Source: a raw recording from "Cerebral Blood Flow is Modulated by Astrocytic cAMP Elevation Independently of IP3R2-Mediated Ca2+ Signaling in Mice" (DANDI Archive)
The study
The authors ask whether raising cAMP in mouse cortical astrocytes, which wrap the brain's blood vessels, changes vessel diameter, and whether this needs calcium release through IP3R2. cAMP is raised with bPAC, a bacterial adenylyl cyclase activated by blue light and delivered to astrocytes by AAV. Astrocyte cAMP, astrocyte calcium or labelled plasma is imaged; comparisons include control mice, IP3R2 knockouts, startle and whisker stimulation.

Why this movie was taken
It is one of many recordings, from the comparison group for the bPAC mice; it was not chosen for what it shows and may be uneventful. Awake male C57BL/6J mouse, about 10 weeks, somatosensory cortex from above, one-photon macroscope. Left: fluorescence of a red astrocytic calcium indicator, brighter when calcium rises; vessels are dark and single cells are not resolved. Right: smoothed change from the first 14 s (mid-grey none, white brighter, black dimmer; ±20.4%). Blue light is on from 14.2 to 15.2 s; the even flash then is light leaking into the camera. The clip covers 0 to 89.4 s of a longer recording, 150 frames about 0.6 s apart, each averaging 3 raw frames (5 Hz). Blood volume, movement and bleaching also alter brightness; motion and bleaching are uncorrected. Spatial scale not recorded.

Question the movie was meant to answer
In an awake control mouse, does astrocyte calcium fluorescence change around or after a 1 s blue-light pulse, and if so when and where?

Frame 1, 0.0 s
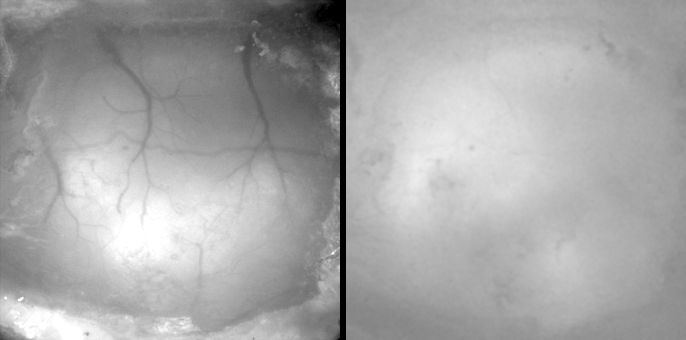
Astrocytes tile the cortex beneath this window and press their endfeet against its blood vessels, here the dark, branching surface trunks and the finer branches leaving them. They carry a red calcium indicator, so the glow pools calcium over many astrocytes. In other work, noradrenaline released during arousal or startle drives large astrocyte calcium rises [PMC6981284], mainly by IP3 opening IP3R2 channels on the endoplasmic reticulum [PMC12293227]. Raising cAMP is the study's separate route to these cells and vessels. This mouse belongs to the comparison group, so the 1 s blue pulse should test what light alone does, including any response to seeing it.

Well before the pulse, the astrocyte signal is already about 10% above its own 14 s average. Nearly the whole cortex reads high, most strongly around and between the left-hand vessels (about 15% beside the far-left one), with another patch near the lower edge. The network may be coming down from a spontaneous, arousal-linked calcium rise, which is common in awake mice. Early bleaching is a poor explanation: the clip opens about 51 s into a longer recording, and another recording of this mouse, under anaesthesia, loses only about 3% in 90 s. A change in blood volume could contribute, and one frame cannot decide. The baseline is therefore not quiet.

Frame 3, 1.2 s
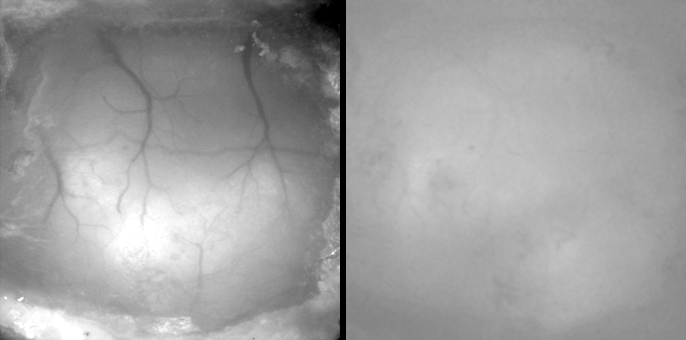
The astrocyte network's signal is falling back toward its 14 s average, as expected if the recording opened on the tail of a calcium rise. The cortex drops from about 11% to 8% above average, nearly all of it after 0.6 s, and the drop is strongest around and between the left-hand vessels, where the signal was highest. The lower patch is still edging up at 0.6 s and fades less afterwards, so the cortex now reads more even. This regional stagger fits astrocytes in different places clearing calcium at slightly different times, with pumps returning it to the endoplasmic reticulum and out of the cells.

The fall is brisk for calcium pooled over many astrocytes, so added blood absorbing some of the light may help, although the trunks show no widening. The margins outside the cortex dim in step with the tissue beside them, the upper and left ones most and the lower one least, as scattered glow from that tissue would. They are not evidence of an unstable lamp. The blue pulse is still 13 s away, so it cannot be the cause.

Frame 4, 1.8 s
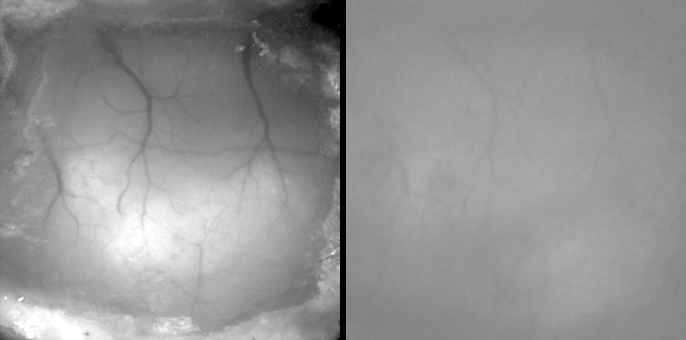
The astrocyte signal keeps falling toward its 14 s average, but blood may now account for more of the loss. Nearly the whole cortex drops again within about 0.6 s, from 8% to 5% above average. The lower patch and the tissue beside the far-left vessel stay among the highest.

The central-left trunk, its descending branches and the far-left vessel now stand out as lines darker than the tissue around them, and the right-hand trunk does so too. Their fluorescence is about 0.5–0.7% further down than that of their surroundings. Slight dilation, putting more light-absorbing blood in the path, would do this and could also dim nearby astrocytes without any fall in calcium. In other awake mice, locomotion dilates cortical arteries [PMC7556878]. A small focus shift would also deepen vessel contrast. A sideways shift does not fit, because the brain has not measurably moved and the lines lack bright partners. The apparent width of the trunks does not change, so dilation remains a guess.

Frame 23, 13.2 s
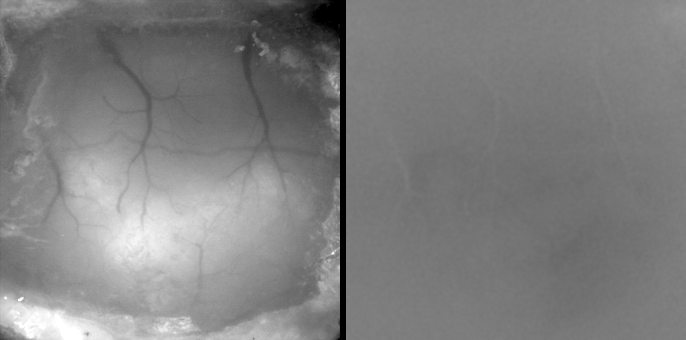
The astrocyte network finishes coming down from its high start and settles low, then begins to recover before any blue light. The signal reaches its average at about 4 s, pauses near 7–8 s, and sinks to about 4% below by 11 s. The lower patch and the tissue beside the far-left vessel, among the highest early on, become the lowest, so those regions swing most. This fits calcium being cleared after a spontaneous rise; bleaching at the rate seen in this mouse under anaesthesia would take only a few tenths of a percent. Some below-average stretch is inevitable, because the reference includes the high start.

By 13.2 s the cortex has regained about 2%, which bleaching cannot do, and the two main trunks and far-left vessel are paler than their surroundings, the reverse of 1.8 s. The trunks have also shifted together by a few percent of their own width, so the mouse has probably just moved. Movement often accompanies arousal, which could be starting a calcium rise. The shift explains part of the paling; mild constriction could add to it, but the trunks do not measurably narrow. The pulse will therefore arrive on a moving baseline.

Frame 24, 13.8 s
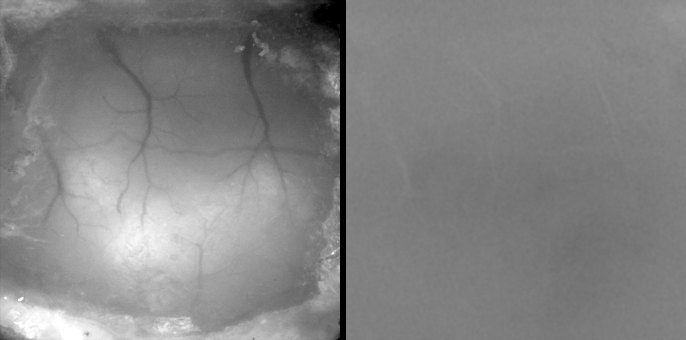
The astrocyte signal continues its recovery just before the blue pulse. The cortex has now regained about 3% since 11.4 s, and its upper part is back at average, while the lower-right tissue and the tissue beside the far-left vessel remain below. Astrocyte calcium is probably drifting back up, from the upper left first, though a small loss of absorbing blood could add to it. The step is small, but it comes before any flash has appeared, so the light cannot have started it.

The two trunks and the far-left vessel stay slightly paler than their surroundings. Along the central trunk and the far-left vessel, the pale line now has a faint darker partner on its right side, and the trunks keep the small common shift that appeared at 13.2 s. The mouse has therefore moved slightly, and arousal linked to that movement is a plausible reason for the recovery. The vessels show no measurable narrowing or widening.

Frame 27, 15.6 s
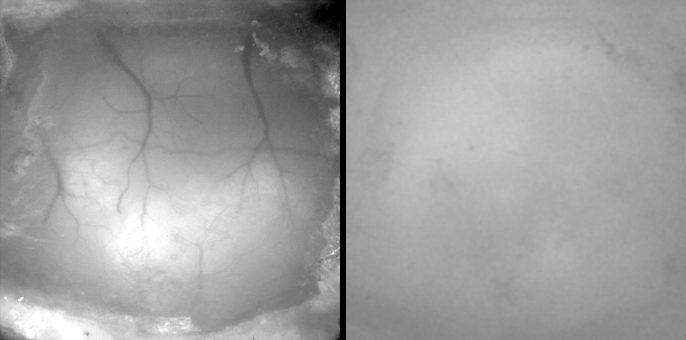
The astrocyte-labelled cortex is clearly brighter just after the blue pulse than just before it, by about 8%, continuing a recovery that began before the light. At 14.4 s light leak dominates, lifting the margins and reflective patches most. By 15.0 s the upper cortex stands out more. At 15.6 s, with the light off, the gain is a broad dome over the cortex, strongest in its upper left. The patches that flared are now relatively dark, so the remaining brightness follows labelled tissue better than leaked light.

Seeing the pulse could have aroused the mouse and released calcium through the noradrenaline pathway, but in other work astrocyte calcium lags locomotion by about 2.5 s [PMC10278990], and only 1.4 s have passed since the light came on. Some red indicators brighten directly under blue light without calcium [PMC3586699]. That is unlikely to supply most of this gain, because in two other control mice given the same pulse the cortex rose little more than 1% or not at all. An arousal that began with the movement near 13.2 s would fit the timing. The vessels give no clear evidence of a calibre change.

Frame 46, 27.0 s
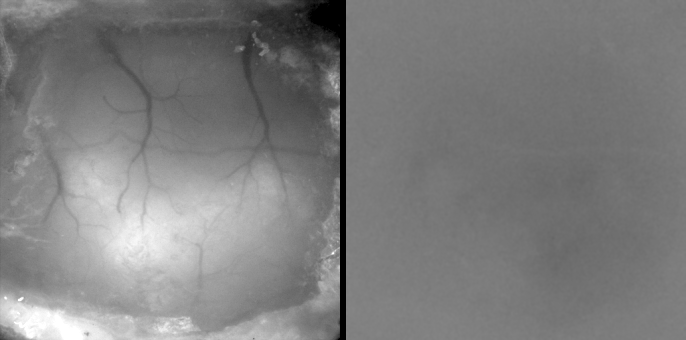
The astrocyte network goes through a transient rise that keeps growing after the blue light is off, then returns to and below its average. The whole cortex climbs from about 8% above average at 15.6 s to a crest of about 10% at 16.2–16.8 s, the upper left cresting first and the lower right at 16.8 s. It falls steeply by 18.6 s, leaving the lower right highest, and is below average by 21.6 s. Direct indicator activation should relax once the light stops, within about a second in R-GECO1 [PMC3586699], so a rise still growing a second later favours real calcium release. Whether seeing the pulse or the arousal already under way caused it, one trial on a moving baseline cannot say.

At 17.4–18.0 s the main trunks and descending branches turn darker than the tissue, by up to about 0.9%. Brief dilation fits; the brain has not shifted, so sideways movement does not, and no widening is measurable. The later shallow low, deepest near 24.6 s, lifts briefly at 25.8–26.4 s and slips again by 27.0 s. It could reflect calcium clearance or more blood; its lower-right patch was already low before the pulse.

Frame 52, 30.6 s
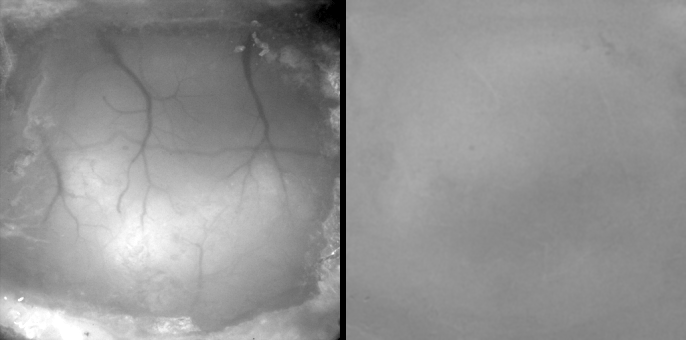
The astrocyte network brightens again without any blue light, more than 12 s after the pulse ended. From a low at 27.6 s the signal climbs steadily, then faster after 29.4 s, passing its average. By 30.6 s the gain is strongest over the upper-left cortex and beside the far-left vessel, about 6% above average, while the centre and lower right lag at about 2%. Bleaching cannot do this; a spontaneous, arousal-linked calcium rise could. The margins brighten with the tissue beside them, the lower one least, as scattered glow would.

The central trunk and far-left vessel turn paler than the tissue from 28.8 s, and the right trunk joins clearly by 30.0 s, before the lines become fainter at 30.6 s. At 30.0 s the trunks shift together by a few percent of their width, in the same direction as just before the pulse, so the mouse has probably moved again. Mild constriction would also reduce absorbing blood and lift the tissue signal, but no narrowing is measurable.

The same sequence of movement, pale vessels and an upper-left gain began before the pulse, so the light was not needed to start that earlier rise.

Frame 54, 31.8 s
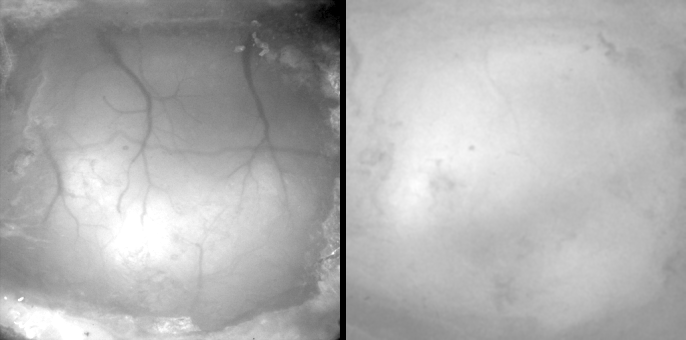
The astrocyte network is now in a strong, accelerating calcium rise, about 16 s after the blue light went off. The cortex climbs from about 4% to 12% above average in two 0.6 s steps of similar size, and the left reaches 16–18%, near the top of the scale, as the raw tissue glow visibly brightens. Tissue beside the far-left vessel is highest. The centre and lower right also rise, but follow the upper left by roughly half a second, with a smooth gradient and no sharp front. That near-synchrony across the whole window fits a broadcast signal, probably noradrenaline released during spontaneous arousal and acting through IP3, better than a slow wave passed from cell to cell.

Mottled patches beside the far-left vessel and near the lower edge, like the reflective deposits, gain less than their surroundings. The same patches flared during the blue flash, so material there probably reflects light, and that constant glow dilutes the fractional change. Weaker indicator is not needed to explain it. The margins brighten as the neighbouring cortex does.

The central trunk goes from pale to a thin light-dark pair, which fits the small common shift of the trunks; constriction is not shown.

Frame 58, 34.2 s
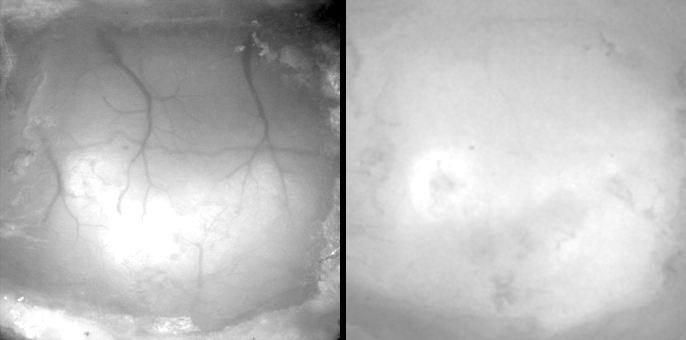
The astrocyte calcium rise reaches its crest and starts to subside on the left while the lower right stays high. Tissue around the left-hand vessels exceeds the +20.4% scale limit from 32.4 s, so its true peak is hidden. The high area broadens rightward through 33.6 s, when the lower right peaks near 19%; by 34.2 s most of the left and upper cortex has dimmed while the lower right has barely changed. This staggered timing cannot be a uniform excitation change. It fits a broadcast signal, probably noradrenaline, acting on regions with different release and clearance rates, since a weaker band persists between left and lower right instead of being swept by a front. The band still brightens where the raw view is already white, so display clipping does not create it.

At 34.2 s a bright ring remains around the mottled left patch. Astrocytes there may clear calcium more slowly, or may have peaked higher above the hidden limit, perhaps because they express more indicator. The patch inside flared in the blue flash, so reflected light probably dilutes its response. The vessels show no measurable calibre change, and the slight dimming could include added blood.

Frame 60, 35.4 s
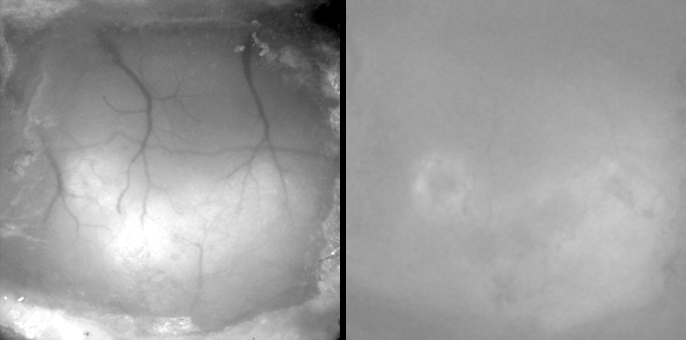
The astrocyte network is coming down quickly from its calcium peak, in a regional order. The cortex drops by about 4% in each 0.6 s step, and by 35.4 s the upper cortex is only about 4% above average. The lower right, at about 10%, and the ring around the mottled left patch stay highest. The ring fades too, so its astrocytes still clear calcium, perhaps from a higher peak rather than more slowly. The weaker band between left and lower right persists.

Pumps returning calcium to the endoplasmic reticulum and out of the cells fit the direction, but such a steep fall suggests another contribution. The main trunks become lines darker than their surroundings, most at 34.8 s, as in the falls near 1.8 and 17.4 s. Dilation following arousal could add absorbing blood and hasten the dimming, though no widening is measurable. The brain has returned to its usual position, so sideways movement does not explain the lines; a focus change still could, and so could indicator signal over the vessels running slightly ahead of the tissue. The margins dim in step with the cortex beside them.

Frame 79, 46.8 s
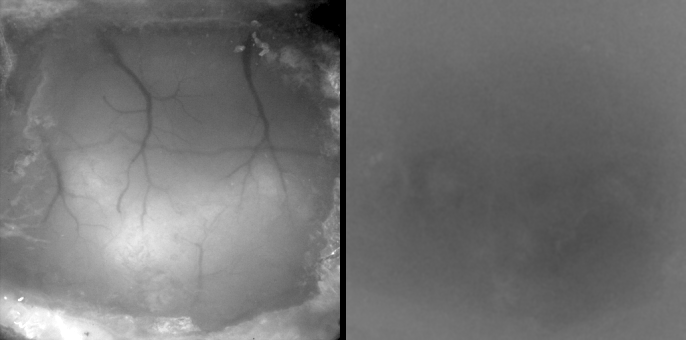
The astrocyte network finishes clearing its large calcium rise and settles below its starting average, lower than in the earlier lows. The signal falls steeply until about 37.2 s, then more slowly to a floor about 6% below average at 43–45 s, as expected when pumps remove calcium fastest while it is high. The upper and left cortex drop first. The lower right lags through 39.0 s, then it and the centre become the deepest regions, and the upper cortex lifts slightly by 46.8 s.

The undershoot need not mean calcium below its resting level, because the reference includes the high start. Bleaching adds a little: at the rate seen in this mouse under anaesthesia it would take about 1.5% by now, a quarter of the depth. The rest, the uneven depth and the late lift need something more, such as regional calcium or blood volume. The central trunk is no longer a dark line, and a faint pale line follows the far-left vessel from about 40.8 s, so sustained dilation of these large vessels is not supported. The mottled left patch now dims less than its surroundings, as expected if constant reflected light dilutes its changes in both directions.

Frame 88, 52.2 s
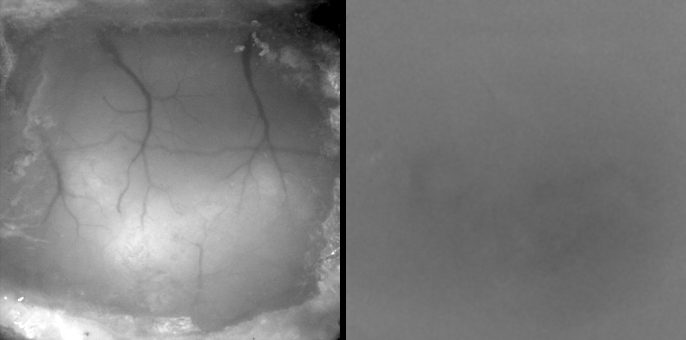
The astrocyte network recovers part of the way from its low without entering another large calcium rise. The signal lifts across the cortex to about 2% below average at 49.2 s, slips back slightly, then holds near 3% below, with the lower right and the ring around the mottled left patch still lowest. A small return of calcium or less absorbing blood could produce this; bleaching cannot.

Both main trunks and the far-left vessel turn paler than the tissue at 48.0 s, most clearly at 48.6 s, and the paling is gone by 49.8 s. Mild constriction could explain this, though no narrowing is measurable; the brain hardly moves, much less than at 13.2 or 30.0 s. Pale vessels preceded larger gains twice before, so they do not by themselves predict a strong calcium rise. Arousal may have been weaker here, or the astrocytes temporarily less responsive after their large release about 15 s earlier. In other work, astrocytes respond much less to a second bout of running within 30 s [PMC10278990].

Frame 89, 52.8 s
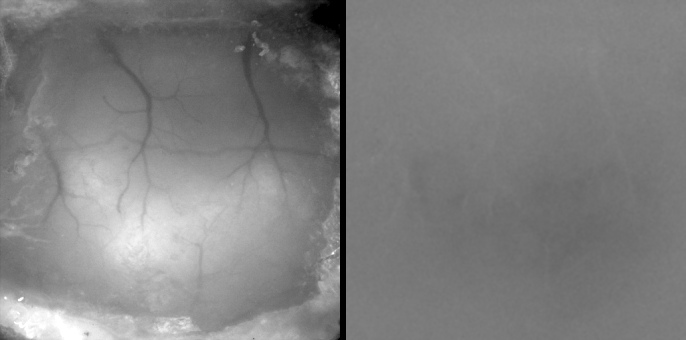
The astrocyte-labelled cortex brightens again within 0.6 s by nearly 2%, most in its upper part, which moves just above average, while the lower right and the ring around the mottled left patch lift less and stay lowest. The step is small and could come from blood as easily as calcium, so it is not yet evidence of a new calcium release.

The right trunk, the central trunk with its descending branches and the small vessel near the lower edge turn paler than the tissue together, as vessels did at 28.8 and 48.0 s. The pale lines run along differently oriented vessels without clear dark partners, and the brain has not measurably shifted, so sideways movement does not explain them. A brief loss of absorbing blood through mild constriction could pale the vessels and lift the tissue signal without any calcium change, but a focus change could do the same, and no narrowing is measurable. The earlier episodes were followed once by a large calcium rise and once by only partial recovery, so this one could go either way.

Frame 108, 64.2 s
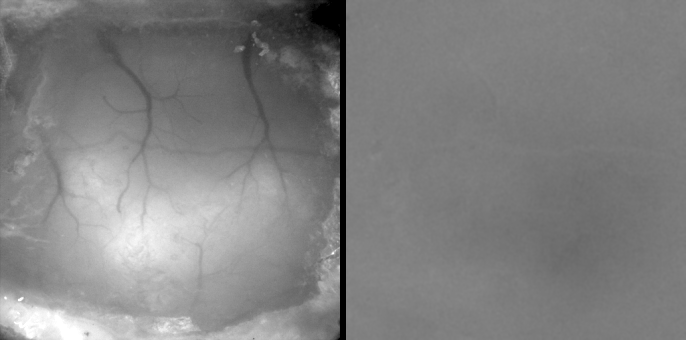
The astrocyte network passes through a shallow, slow low and recovers, with no second large calcium rise. The brightening at 52.8 s crests at 53.4 s, still about 1% below average, and is lost by 54.6 s. The signal then stays near 3.5% below average until about 61 s, climbs to a small crest at 63.6 s and slips slightly by 64.2 s, with the upper and left cortex at about its average. The paling at 52.8 s therefore came to little, which further weakens pale vessels as a sign of coming calcium release.

The tissue around the mottled left patch catches up with its neighbours, while the lower right recovers but stays lowest. Small drifts in resting calcium or blood volume could produce this uneven recovery. Returning this close to average shows that bleaching alone did not set the earlier lows.

The far-left vessel's pale line, with a darker partner at 56.4 s, fades by 64.2 s, when the cross-running vessel is faintly pale. The brain does not measurably move through the low, and the other trunks stay near their surroundings, so a common change of vessel calibre is not supported.

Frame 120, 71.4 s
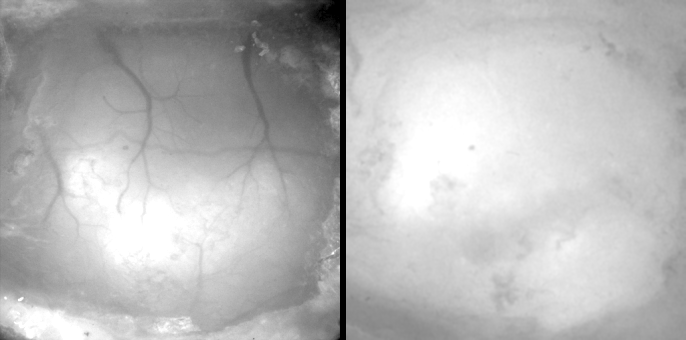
The astrocyte network enters a second large calcium rise, about 55 s after the blue light ended. The signal first steps up to a plateau about 2% above average at 66–68 s, gathers pace by 69.0 s, then accelerates to about 15% at 71.4 s, when tissue around the left-hand vessels passes the +20.4% limit. The left leads, but the lower right follows within about 0.3 s, with the weaker band between them and no clear front. This repeats the first large rise without light and fits a broadcast arousal signal, probably noradrenaline, engaging the same responsive regions. Astrocytes can evidently respond strongly again about 40 s after the last crest, so any reduced responsiveness was temporary.

The mottled patches again gain less. The margins brighten in step with the cortex beside them, as scattered glow would.

The vessels pale at 65.4–66.0 s, turn dark or lose that paling at 67.2 s as the signal pauses, and are pale again at 69.0–70.2 s. At 70.2 s the trunks shift together by a few percent of their width, as at 13.2 and 30.0 s, so movement again accompanies the start of a rise. Mild constriction remains possible, with no narrowing measurable.

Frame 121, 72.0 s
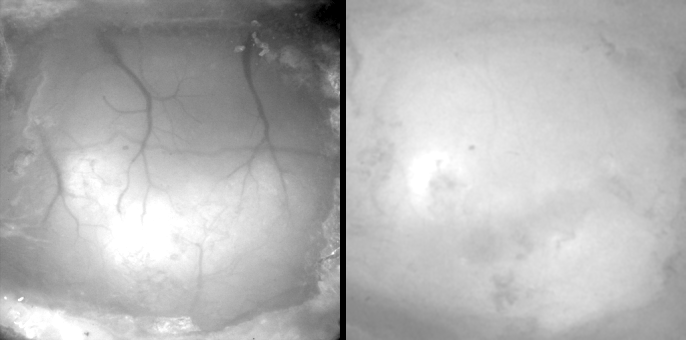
The astrocyte network has crested in its second large calcium rise and is already coming down, in the same regional order as near 34 s. Within 0.6 s the left cortex dims from about 19%, at or near the +20.4% limit, to about 16%, and the upper cortex falls too, although both stay clearly above average. The lower right hardly changes, near 15%, and only the ring around the mottled left patch still exceeds the limit, mainly on its left side. Because this order repeats, it probably reflects stable local differences in indicator, calcium release or clearance. The clipped ring cannot show whether its cells peak higher or clear more slowly.

The central trunk now shows as a faint line darker than its surroundings, as in earlier falls, so added absorbing blood after arousal may contribute to the drop. A focus change could also produce this, but the brain is no longer displaced as it was at 70.2 s, and no widening is measurable. The margins dim in step with the cortex beside them, the upper and left ones most, so they do not point to a separate loss that is not calcium.

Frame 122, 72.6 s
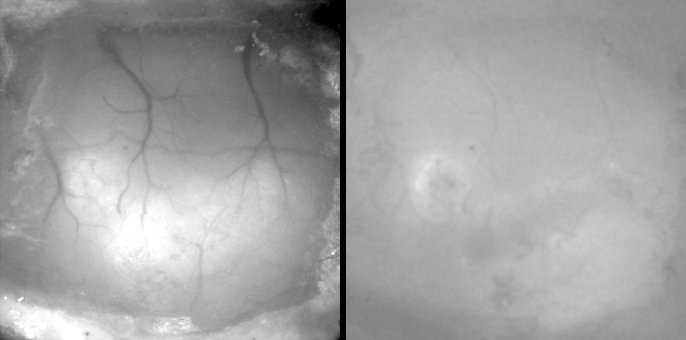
The astrocyte network continues its fast descent from the second calcium peak, losing about 5% in 0.6 s, with the upper and left cortex losing most and now only moderately above average. The lower right falls less and is again higher than most of the cortex, as it was after the first peak. The ring around the mottled left patch drops back below the scale limit, strongest on its left side. Its astrocytes are therefore clearing calcium too, so their lasting brightness could reflect a higher peak as easily as slower clearance. The mottled centre stays lower, where light reflected by overlying material probably dilutes the change.

The central trunk, its descending branches and, faintly, the right trunk are darker than the tissue. Added blood after arousal could explain this and steepen the fall. Part of the central trunk has a faint pale partner on its right, which fits the slow drift of the brain since the start of the clip, but the darkening itself recurs in each fall without a new shift, and no widening is measurable. The margins dim with their neighbouring cortex, as scattered glow would.

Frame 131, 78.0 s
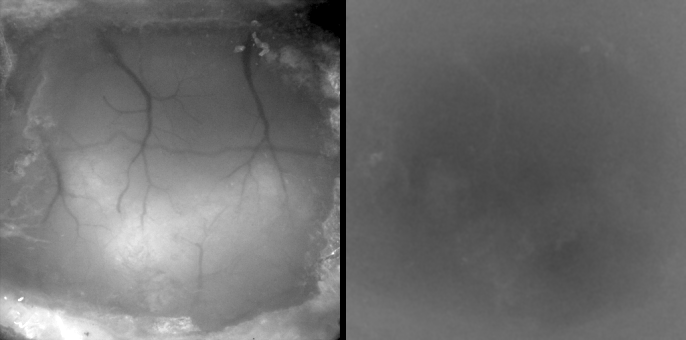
The astrocyte network finishes clearing its second large calcium rise and passes into another undershoot. The signal falls fastest up to 74.4 s, when most of the cortex is already below average, then sinks more slowly to about 7% below by 78.0 s. This two-speed decline repeats the first one and fits pumps removing calcium fastest while it is high.

The lower right is still raised at 73.2 s, but a patch within it is among the darkest tissue by 75.6 s, as is the centre by 78.0 s. The ring around the mottled left patch largely merges with its neighbours by 74.4 s, so any slower clearance there is brief.

The central trunk's dark line fades by 74.4 s and is faintly pale from 75.6 s. Large-vessel dilation therefore does not obviously persist; weaker indicator signal over the vessel, sharing less of the tissue's swing, could also explain this reversal. Bleaching probably deepens the undershoot, but at the rate seen in this mouse under anaesthesia it accounts for only 2–3% of it, leaving room for calcium or added blood.

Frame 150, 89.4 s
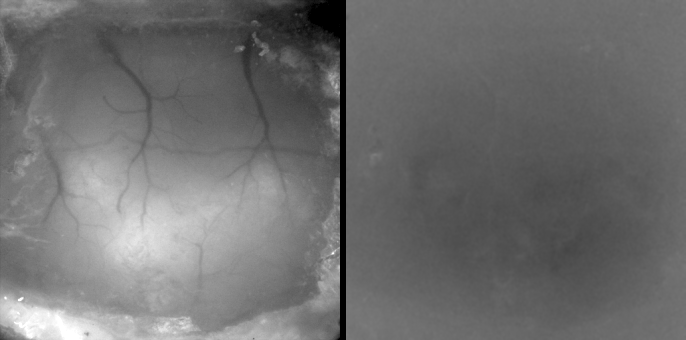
The astrocyte network reaches the floor of its second undershoot, nearly 8% below average, at about 80–84 s and recovers only partway, with no third large calcium rise by the end of the clip. The signal lifts little through 86.4 s, then faster to about 5% below at 88 s, mainly in the upper cortex, and slips slightly by 89.4 s. The lower right and centre stay lowest, as after the first rise. Calcium returning toward rest or less absorbing blood could do this; bleaching cannot.

The central trunk with its descending branches and the far-left vessel are palest at 87.6 s, when the tissue is less depressed, so weaker indicator over vessels, my suggestion at 78.0 s, does not suffice. Mild constriction or a focus change remains possible; no narrowing is measurable. Signal over the vessels running slightly ahead of the tissue would also pale them whenever the cortex brightens.

Overall, this control cortex shows a rise of about 11% around the pulse, already starting before the light, that this single trial cannot attribute to light, and two larger rises, probably spontaneous, long afterwards.

